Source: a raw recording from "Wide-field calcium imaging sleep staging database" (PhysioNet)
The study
A collection of GCaMP recordings from 12 mice at 16.81 Hz, scored by the authors in 10 s epochs as wake, NREM sleep, REM sleep or artefact. It pairs images of cortical activity with sleep-stage labels.

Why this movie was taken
It is one recording of many, from mouse Ms1. This minute was picked to include a change of state if there was one, not for what the images show, so it may be uneventful. The authors' scores are REM sleep for 0-30 s and awake for 30-60 s; scores are per 10 s, so the exact moment of change is not known. No stimulus is described. A single view shows the whole dorsal cortex, front apparently up, black outside the brain. Grey level reports the GCaMP calcium signal as processed by the authors: mid-grey baseline, white +1.7%, black -1.7%, one contrast throughout. There are 504 frames over 60 s, each the mean of 2 (about 0.12 s per frame); enlarged 4-fold, scale not recorded. Single cells are not resolved. The whole-brain mean appears to have been removed, so shared slow waves are hidden and regions can look opposed. Genotype and expressing cells are not stated.

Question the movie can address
How, if at all, do the spatial pattern and timing of cortical calcium signals differ between the epochs scored REM sleep and awake?

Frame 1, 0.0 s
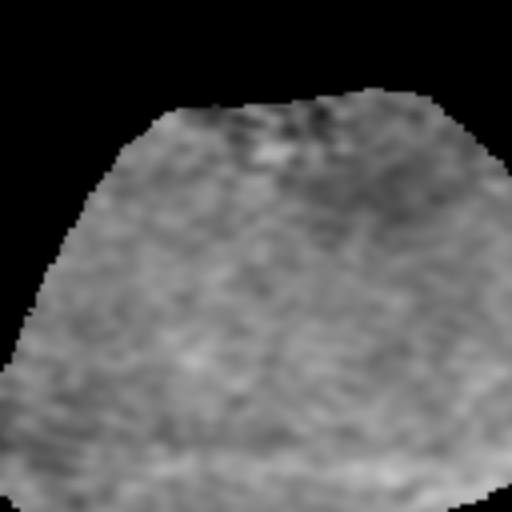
The dorsal cortex of mouse Ms1 is imaged as a sheet of interconnected areas: frontal and motor cortex in front, somatosensory cortex in the middle and sides, and retrosplenial and visual cortex behind. When neurons fire, calcium enters through voltage-gated channels and GCaMP brightens, so each point pools the activity of many cell bodies, dendrites and axons, lagging spikes by a fraction of a second or so. Thalamic and callosal connections coordinate these areas, while acetylcholine and noradrenaline set their mode. From other work, cholinergic tone is high in both REM and wake, but locus coeruleus noradrenergic neurons are nearly silent in REM and resume at waking. The recording asks whether that change of state reorganises regional calcium activity.

The mouse is scored as in REM sleep, and most of its cortex sits near baseline with only weak, patchy differences. Frontal, probably motor, cortex on one side is modestly below the brain-wide mean, while a band along the posterior edge is slightly above it. Because the shared signal seems to have been removed, this means relatively less activity in front, not necessarily silence. Sharp mottling at the anterior edge is more likely vessels or motion than neuronal patches. One frame cannot confirm REM.

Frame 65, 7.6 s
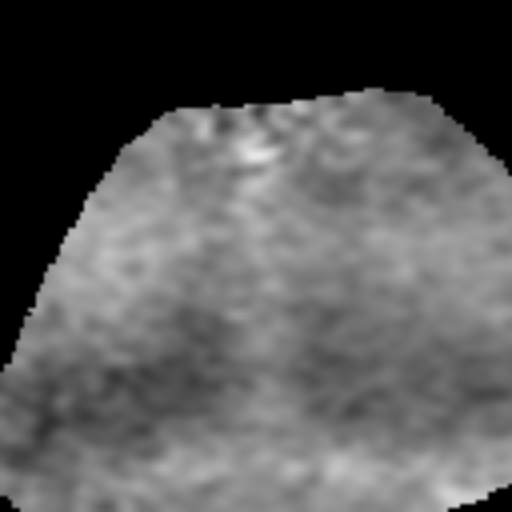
The cortex shifts its balance between front and back within an epoch still scored REM. By 1.3 s, the frontal deficit involves probable motor cortex in both hemispheres. It then fades on the weaker side but lasts to about 6.3 s on the other, while lateral, probably somatosensory, cortex rises on both sides from 5.1 s. By 7.6 s the frontal deficit has largely lifted, and a broad parietal-to-visual territory has fallen below the brain-wide mean on both sides, more deeply on one.

Matching changes across hemispheres suggest callosal connections or shared thalamic and neuromodulatory input. The midline behaves separately: its posterior part stays near baseline during the dip, and its anterior part brightens weakly at about 2-4 s, between the two frontal deficits. Retrosplenial or medial frontal firing, or the overlying sagittal sinus, could explain this. Other mouse imaging, also with the shared signal removed, finds motor cortex suppressed and visual and retrosplenial cortex relatively active in REM (PMC9653484); the early pattern fits that, the later one less so. With the shared signal removed, a frontal and lateral rise could produce part of the posterior dip. REM here is therefore not one fixed map.

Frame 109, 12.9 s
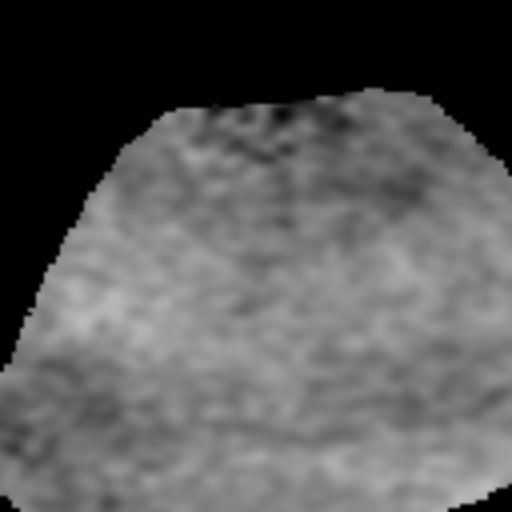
Still in epochs scored REM, the cortex holds its parietal-to-visual deficit for several seconds, then lets it fade. Both hemispheres stay below the brain-wide mean there through about 12.0 s, gradually weakening; by 12.9 s a clear dip survives mainly in posterolateral cortex on one side. GCaMP usually decays within about a second, so this persistence suggests a sustained difference in firing, perhaps set by thalamic or cholinergic drive, although residual blood-volume signal could also change this slowly.

Probable somatosensory cortex forms paired lateral patches above the mean, clearest around 10.3-11.1 s, again favouring callosal or shared input. One patch outlasts most of the posterior deficit, so the two are not simply mirror images created by mean removal. Frontal cortex changes faster: it sits near or slightly above the mean at 12.0 s, then falls by 12.9 s, more strongly on one side. This resembles the early frontal deficit, but one frame cannot show whether it will last.

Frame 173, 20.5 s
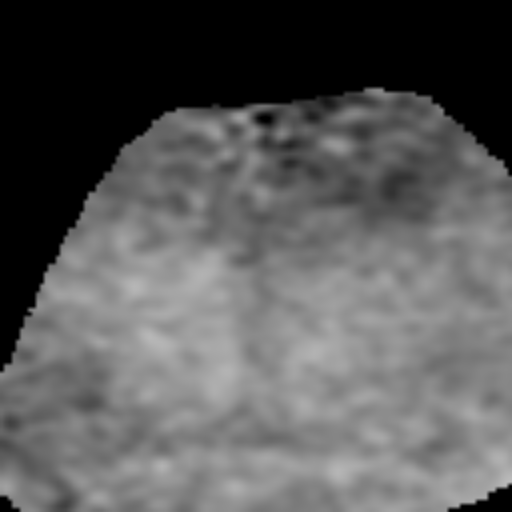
The cortex settles into a front-low, middle-high balance, still within epochs scored REM. The frontal deficit seen at 12.9 s does last: from about 14 s probable motor cortex stays below the brain-wide mean in both hemispheres, by roughly 0.3% on one side and 0.5% on the other. The weaker side hardly changes; the stronger side eases once, around 18-19 s, then deepens again by 20.5 s. Apart from that easing, differences between single frames are mostly a fast ripple of a fraction of a second. So this is a steady bilateral state lasting some six seconds, as a sustained bias in thalamic or neuromodulatory drive could produce, though slow blood-volume signal remains possible. Relative motor suppression is what other imaging reports for mouse REM (PMC9653484).

Probable somatosensory cortex rises on both sides at 15.4 s. By 18.0 and again at 20.5 s the relative rise lies closer to the midline, in probable medial sensorimotor and parietal cortex. This could be travel or separate areas taking turns. Posterolateral cortex on one side stays low through 19.2 s and only partly recovers; such lasting one-sidedness could reflect local physiology or uneven optical access.

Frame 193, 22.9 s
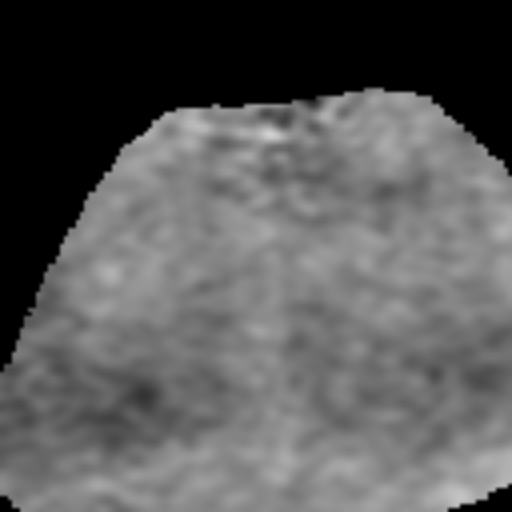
The cortex swings back from front-low to posterior-low while still scored REM, returning to a balance much like that at 7.6 s. The frontal deficit peaks around 20.9 s, eases by 21.7 s, returns at 22.1 s mainly in probable motor cortex of one hemisphere, then largely fades by 22.9 s. Posterolateral cortex on the other side deepens from about 21.4 s, and by 22.9 s parietal-to-visual cortex is below the brain-wide mean in both hemispheres, replacing the medial parietal rise seen at 20.5 s.

Both deficits coexist at 22.1 s, so front and back are not a strict seesaw; they probably follow partly separate thalamic or neuromodulatory inputs. The second hemisphere joins later and more weakly, which argues against perfectly simultaneous shared drive, though unequal signal strength could hide its onset. The midline and posterior edge again escape the dip. This recurrence suggests REM cortex revisits a few regional patterns, and gives no clear sign of waking yet.

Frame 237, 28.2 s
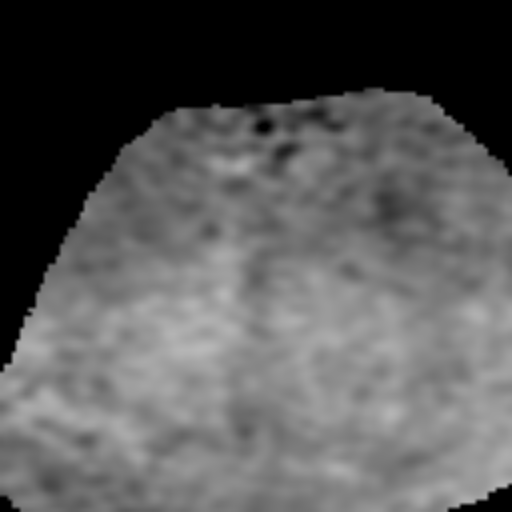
The cortex holds its posterior-low balance for several seconds, then reverses it abruptly while still scored REM. Parietal-to-visual cortex stays below the brain-wide mean in both hemispheres until about 27.2 s, at a nearly constant depth medially, while posterolateral cortex on the deeper side recovers only partly. Frontal, probably motor, cortex follows a different course: it rises to its highest level so far around 24-24.5 s, about 0.4% above the mean in both hemispheres, and declines to near the mean by 26.5 s. The two regions are therefore not a strict seesaw. By 28.2 s frontal cortex is low on both sides and a broad sensorimotor-to-parietal territory is high.

The reversal takes well under a second after more than four seconds of stability, which suggests a rapid change in thalamic or neuromodulatory drive; blood volume usually changes more slowly, though a movement could also contribute. The midline again follows the flanking cortex only weakly, in a rise as well as a dip, which fits sinus cover or separately driven retrosplenial cortex. The new pattern resembles the front-low states at 15.4 and 20.5 s but is broader. It could be another REM fluctuation or early arousal; one frame cannot decide.

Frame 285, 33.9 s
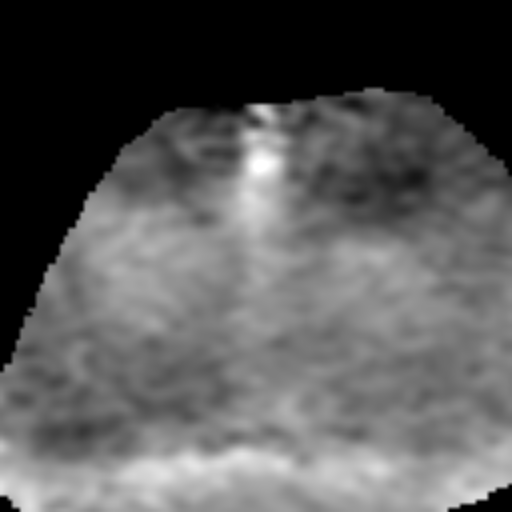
The cortex enters the epochs scored awake without an abrupt reorganisation at 30 s, then changes sharply at about 33.8 s. The front-low pattern of 28.2 s eases slightly by 29.1-30.1 s but does not clear. Probable sensorimotor cortex then rises from about 31 s, strongest in one hemisphere at 32.9 s with a weaker partner opposite, while posterolateral cortex on the stronger side falls. Renewed thalamic and noradrenergic drive at arousal could favour sensorimotor firing, but similar paired rises occurred in REM.

Between 33.6 and 33.8 s, within a single 0.12 s frame, the whole posterior margin brightens by about 0.4-0.5% and frontal cortex falls by a similar amount on both sides; the anterior midline, low just before, brightens at about the same moment. Arterioles constrict over a few seconds when mice wake from REM (PMC7758068), so so sudden a step across distant sites is more likely a brain movement on arousal, although neuronal calcium can rise this fast. The sites roughly match the large venous sinuses, whose edges would show a displacement strongly. Mean removal would deepen the apparent frontal loss. Blood volume or medial frontal and retrosplenial firing may add to what follows; the images cannot yet separate them.

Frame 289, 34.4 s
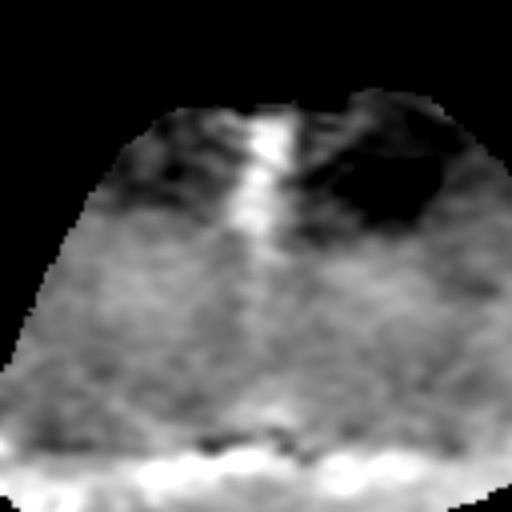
The cortex intensifies the pattern seen at 33.9 s: frontal, probably motor, cortex drops well below the brain-wide mean in both hemispheres, while the anterior midline and posterior margin climb to the top of the scale. The change therefore lasts at least half a second and is no one-frame flicker. The frontal loss builds gradually, then plunges between 34.2 and 34.4 s, passing the display floor on one side. Sensorimotor cortex just behind stays modestly high on both sides, and the posterolateral deficit eases.

Falling calcium alone probably cannot explain the plunge, because GCaMP usually decays over a few tenths of a second or longer. A cortex-wide rise at arousal that frontal neurons fail to share could produce it after mean removal. Movement is also plausible, given the sharp edges and sinus-like bright sites. Other work shows vessels constricting after REM, but that normally takes seconds. This exceeds any earlier REM fluctuation, yet does not by itself show motor cortex falling silent.

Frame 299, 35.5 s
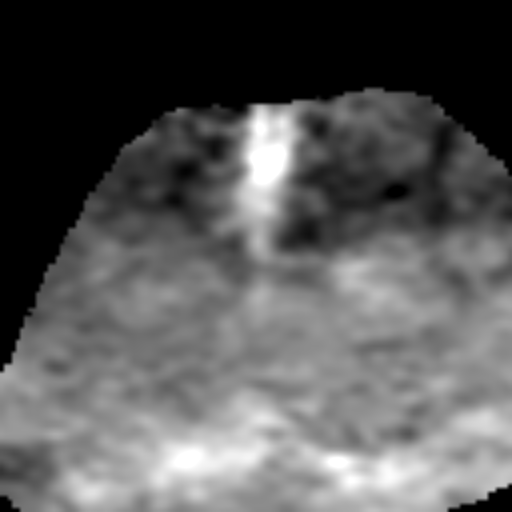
The cortex keeps its frontal-low, midline-high pattern for another second, while its posterior margin begins to flicker from side to side, probably because the brain is rocking slightly under the skull. Probable motor cortex reaches its deepest deficit at about 34.5-34.6 s, beyond the display floor on one side, then recovers to a moderate bilateral deficit by 35.0 s that fluctuates. At 34.6 s one end of the posterior margin drops from the top of the scale to the mean within 0.12 s while the other stays bright; it returns by 35.2-35.3 s, drops again at 35.4 s, and by 35.5 s the opposite end is bright instead. Neither GCaMP decay nor blood volume should do this so fast and repeatedly, so small movements of waking behaviour are the likeliest cause, and they make movement a stronger explanation for the plunge too.

The anterior midline stays near the top of the scale while the frontal deficit eases, so the two are not simply mirror images; sinus blood volume, a lasting displacement or medial frontal firing could sustain it. Visual and retrosplenial cortex in front of the margin is modestly high by 35.5 s. Sensorimotor cortex flattens, staying raised mainly in one hemisphere.

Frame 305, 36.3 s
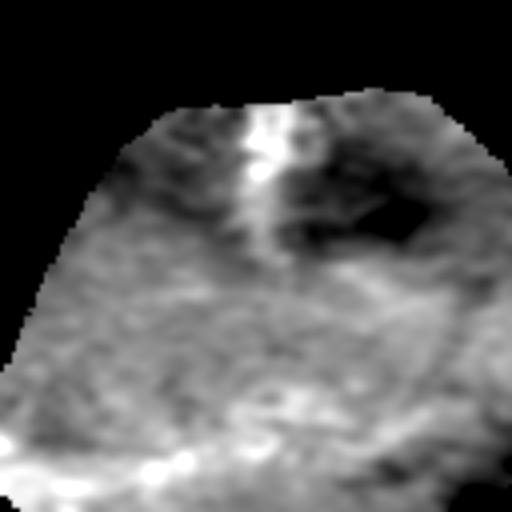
The mouse's brain probably shifts slightly under the skull again here, as an arousal movement could cause, on top of the continuing front-low pattern. Two paired sites along the posterior margin, near the transverse sinuses, stay high through 35.9 s. By 36.0 s one has fallen from the top of the scale to around the mean or below, and by 36.3 s its posterolateral corner is at the floor while the opposite margin brightens. A fall that large in about 0.12 s is too fast for GCaMP decay or blood volume, and the left-right opposition and vessel-like streaks fit tilt or displacement better than visual cortex switching off. Coming after the similar one-sided drops at 34.6 and 35.4 s, it suggests a series of small movements rather than one jolt.

Frontal, probably motor, cortex deepens bilaterally at 35.8-35.9 s, eases, then deepens mainly on one side by 36.3 s. The anterior midline stays high throughout, and central sensorimotor and parietal cortex barely changes, so a slower neural or vascular component probably persists too.

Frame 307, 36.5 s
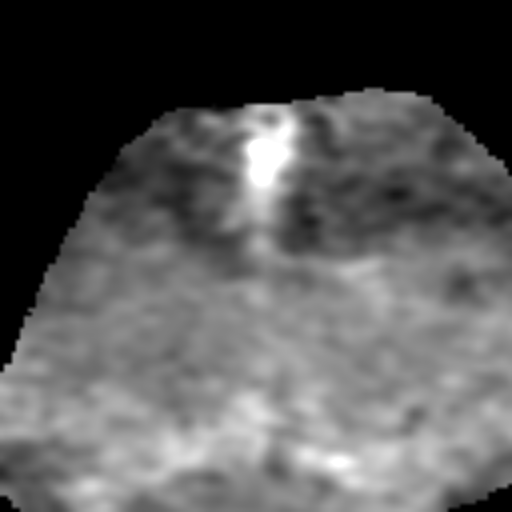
The brain probably rocks back toward its earlier position, undoing the displacement of 36.3 s much as it did after the earlier shifts. Both sides of that left-right opposition collapse together: by 36.4 s the bright posterior margin has dropped to near or slightly below the brain-wide mean at its outer end, the opposite corner has risen from the floor, and by 36.5 s the vessel-like streaks have softened. GCaMP decay or blood volume would hardly reverse two distant edges within about 0.12 s, so this supports tilt or movement over visual cortex switching. Reversals every half second or so suggest a bout of waking behaviour, perhaps grooming or struggling, but no body signal is shown.

A slower pattern remains. Frontal, probably motor, cortex recovers from its one-sided extreme to a moderate deficit in both hemispheres, so much of the asymmetry at 36.3 s was probably movement too. The anterior midline stays at the top of the scale, and probable visual and retrosplenial cortex is modestly high on both sides. Medial neuronal firing, sinus blood volume or a lasting small shift after arousal could each sustain this; sensorimotor cortex stays near the mean.

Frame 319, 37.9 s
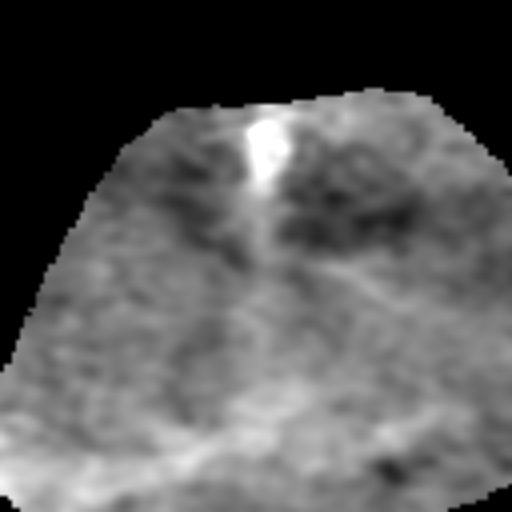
The cortex keeps its front-low, midline-high pattern, now about four seconds old, but the frontal deficit starts to shrink and the brain comes to rest in a new position. Between 36.7 and 37.0 s one posterolateral margin, low at 36.5 s, turns bright, and the anterolateral margin of the opposite hemisphere rises from well below the mean toward it, reaching it by about 37.5 s. Both changes hold through 37.9 s, and the rapid side-to-side reversals stop, as if the movement bout ended with the brain slightly displaced. A thin oblique streak behind the frontal deficit, present since about 35 s, is probably a pial vessel revealed by displacement or a change in calibre.

Frontal, probably motor, cortex deepens briefly at 36.7 s, then recovers unevenly: its lateral part regains nearly half of its deficit by 37.9 s in one hemisphere and about a third in the other, while a patch beside the midline stays nearly 1% below the mean. A recovery over seconds suits returning firing or altered blood volume after arousal better than the fast movements do. Central sensorimotor cortex stays near the mean, so this is not a uniform cortical reorganisation.

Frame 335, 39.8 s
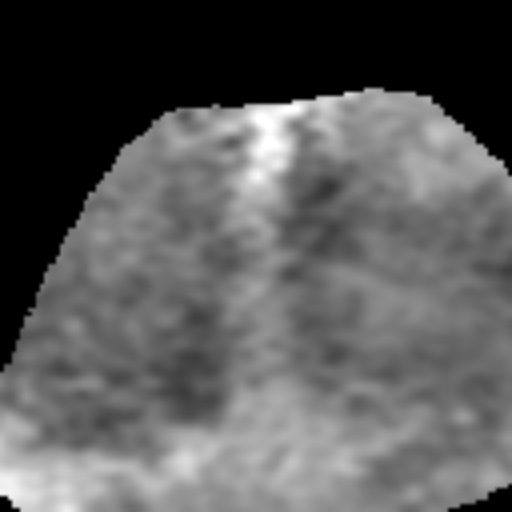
The cortex continues to leave the front-low state that followed waking, about six seconds after it formed. Lateral frontal, probably motor, cortex climbs steadily in both hemispheres, interrupted only by small fluctuations as at 38.5 s: one hemisphere is near the brain-wide mean by 39.2 s, while the other keeps a shrinking deficit beside the midline at 39.8 s. This gradual recovery over some three seconds suits returning firing or slowly changing blood volume better than a single movement.

Meanwhile medial parietal and posterolateral cortex in one hemisphere falls from about 38 s and is clearly low by 39.8 s, with a weaker counterpart opposite. As front and back exchange places, the cortex seems to be turning toward the opposite balance from the front-low one, not returning to a REM map: the dip is more medial and one-sided than the REM posterior dips.

The midline stays high and now forms a nearly continuous band, brightest in front. Its match to the sagittal sinus favours altered blood absorption after arousal or a lasting displacement, although medial cortical firing remains possible. In other mice, locomotion quickly lowers haemoglobin in veins draining to this sinus (PMC11931294), which would brighten it. The posterior margin also stays bright on one side, so waking's effects have not fully cleared.

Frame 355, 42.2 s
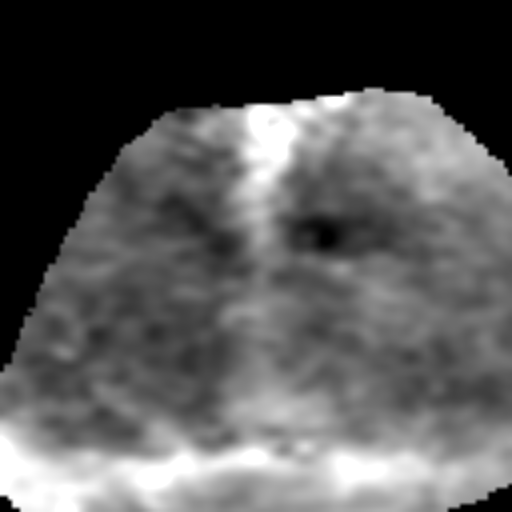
The awake cortex first drifts slowly, then is hit by a second abrupt event resembling the one at 33.8-34.4 s but much weaker. From 40.2 to 41.9 s the medial parietal deficit spreads into sensorimotor and posterior cortex on both sides of the midline, while anterolateral frontal cortex in one hemisphere rises, most clearly at 41.4-41.9 s. Firing could shift at this pace, though mean removal against the bright midline and edges may exaggerate the bilateral fall.

Between 42.1 and 42.2 s, within one 0.12 s frame, the posterior margin brightens toward the top of the scale across both hemispheres, and frontal, probably motor, cortex drops on both sides by about half a percent, a step much like that at 33.8 s. It reaches the floor only at one compact spot beside the midline; lateral frontal cortex stays far above its earlier plunge. The speed, the sinus-like margin and the small, sharp-edged spot favour brain movement over motor neurons falling silent. Recurrence about eight seconds later suggests events of waking behaviour, not a signature of the REM-to-wake switch alone. The slow frontal recovery is interrupted here.

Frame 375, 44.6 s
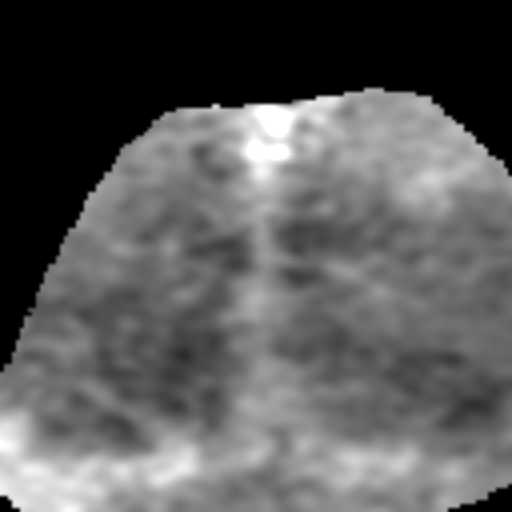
The awake cortex sheds the extreme frontal part of the second event within about 0.4 s, then relaxes unevenly toward its earlier drift. Frontal, probably motor, cortex leaves the display floor by 42.6 s, weakens by 43.4 s, dips again at 43.7-43.8 s and is only mildly low by 44.6 s. The posterior margin is slower: it stays bright, with peaks around 42.8 and 43.7 s, until about 43.9 s, and its second peak coincides with the frontal dip. At 43.8 s a thin dark rim lies against that bright margin at the posterior midline, as a shifted vessel edge would. This suggests small repeated brain movements, perhaps from waking behaviour, although mean removal could also link the two regions.

A slower pattern re-emerges underneath: by 44.6 s medial parietal cortex in one hemisphere and posterolateral cortex in the other are low, while anterolateral frontal cortex is high on one side. This resembles the balance before the event, so slower regional firing or blood-volume differences probably persisted through it. The anterior midline stays saturated, but its bright part shortens, suggesting partial recovery of sinus blood volume or position.

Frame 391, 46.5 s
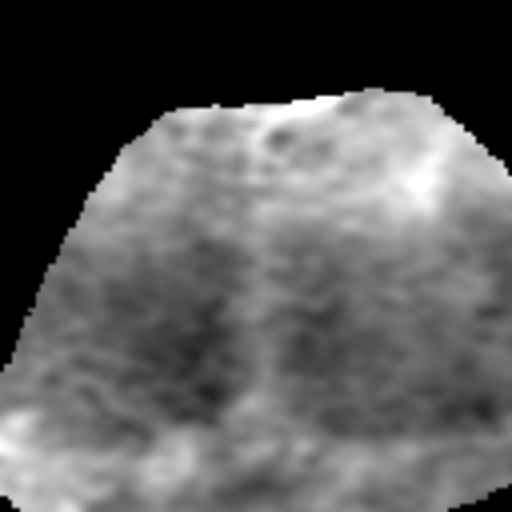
The awake cortex leaves the pattern that followed the first waking event and becomes front-high and posterior-low. Two processes seem to overlap. Slowly, anterolateral frontal cortex in one hemisphere rises from about 44 s, gaining nearly 1% by 46.5 s, when its brightest part nears the display ceiling; a weaker rise follows opposite, and medial parietal cortex stays low on both sides. This pace suits stronger frontal firing, perhaps in motor circuits during waking behaviour, although blood volume could contribute and mean removal may deepen the posterior loss.

Abruptly, between 46.2 and 46.5 s, the narrow deficits beside the midline and the oblique vessel-like streak disappear together. The anterior midline, saturated until 45.6 s, had already dimmed in steps and now loses its bright core. Their near-joint loss suggests the brain shifted back toward its earlier position, so displacement probably explained more of the sustained midline signal than medial firing did. The resulting balance only loosely recalls REM at 22.9-24.7 s: frontal cortex is now above any level it reached in the REM-scored epochs, and the dip is centred on medial parietal rather than posterolateral cortex. It is closer to the reverse of the front-low REM map.

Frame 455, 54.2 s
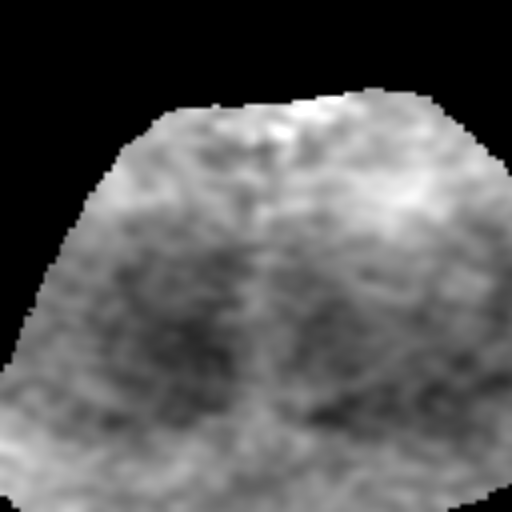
The awake cortex holds its front-high, posterior-low balance for almost eight seconds, the steadiest pattern so far. Anterolateral frontal cortex stays about 1% above the brain-wide mean in one hemisphere, while its partner opposite climbs slowly from roughly 0.3 to 0.6%; medial parietal cortex stays low on both sides of a near-baseline midline. GCaMP decay alone cannot sustain this, so frontal firing probably remains relatively strong, perhaps in motor circuits during waking behaviour; slow blood-volume change and mean removal may add to the contrast. Other imaging finds mouse motor cortex most active in wake and suppressed in REM (PMC9653484), and this map is nearly the reverse of the front-low REM map. It shares only part of its layout with REM at 22.9-24.7 s, when the frontal rise was less than half as strong in the leading hemisphere and brief.

At 48.8-49.1 s the posterior margin brightens against a sharp dark rim and the frontal peak dims, and by 50.3 s both have reversed. This looks like a weaker version of the 33.8 and 42.2 s events, probably another small movement, and the slower pattern survives it. By 52.8-54.2 s a posterior strip, probably visual cortex, becomes distinctly dark in the hemisphere with the stronger frontal signal; reduced firing or a vessel could explain its narrow shape.

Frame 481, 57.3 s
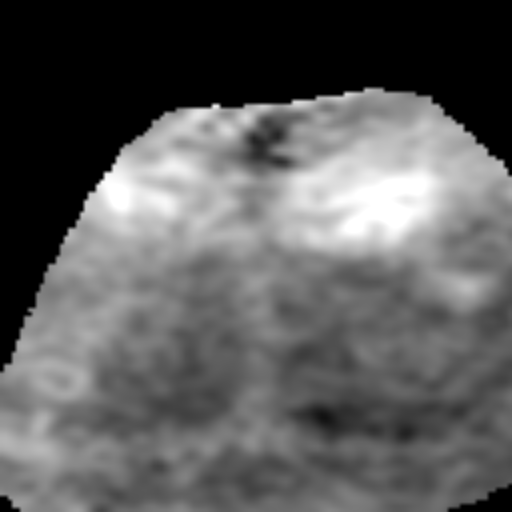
The awake cortex keeps its front-high, posterior-low balance, now over ten seconds old, as the weaker frontal hemisphere catches up. From about 55 to 57.3 s anterolateral frontal cortex on that side climbs from roughly 0.6 to 0.9% above the brain-wide mean, while the stronger side stays near a 1.1-1.2% plateau. Medial parietal cortex recovers slowly in the more depressed hemisphere. A rise over two seconds suits growing activity in frontal, probably motor, circuits, perhaps accompanying bilateral waking behaviour, although blood volume could contribute.

At 57.3 s both frontal regions touch the display ceiling, but this peak lasts a single frame and rides on a fast bilateral ripple with peaks about half a second apart, so it is no separate burst. The ripple could be neural, respiratory or pulse-related; comparable ripple occurred in REM. Movement may also contribute: a sharp dark spot at the anterior midline and a ring-like outline posterolaterally appear with the peak, and the posterior margin dims. A small lateral, probably somatosensory, patch already visible by about 53 s stays modestly bright.

The posterior strip I called probable visual cortex gains a thin curved counterpart opposite at 55.2-56.2 s, so a vessel edge now seems likelier.

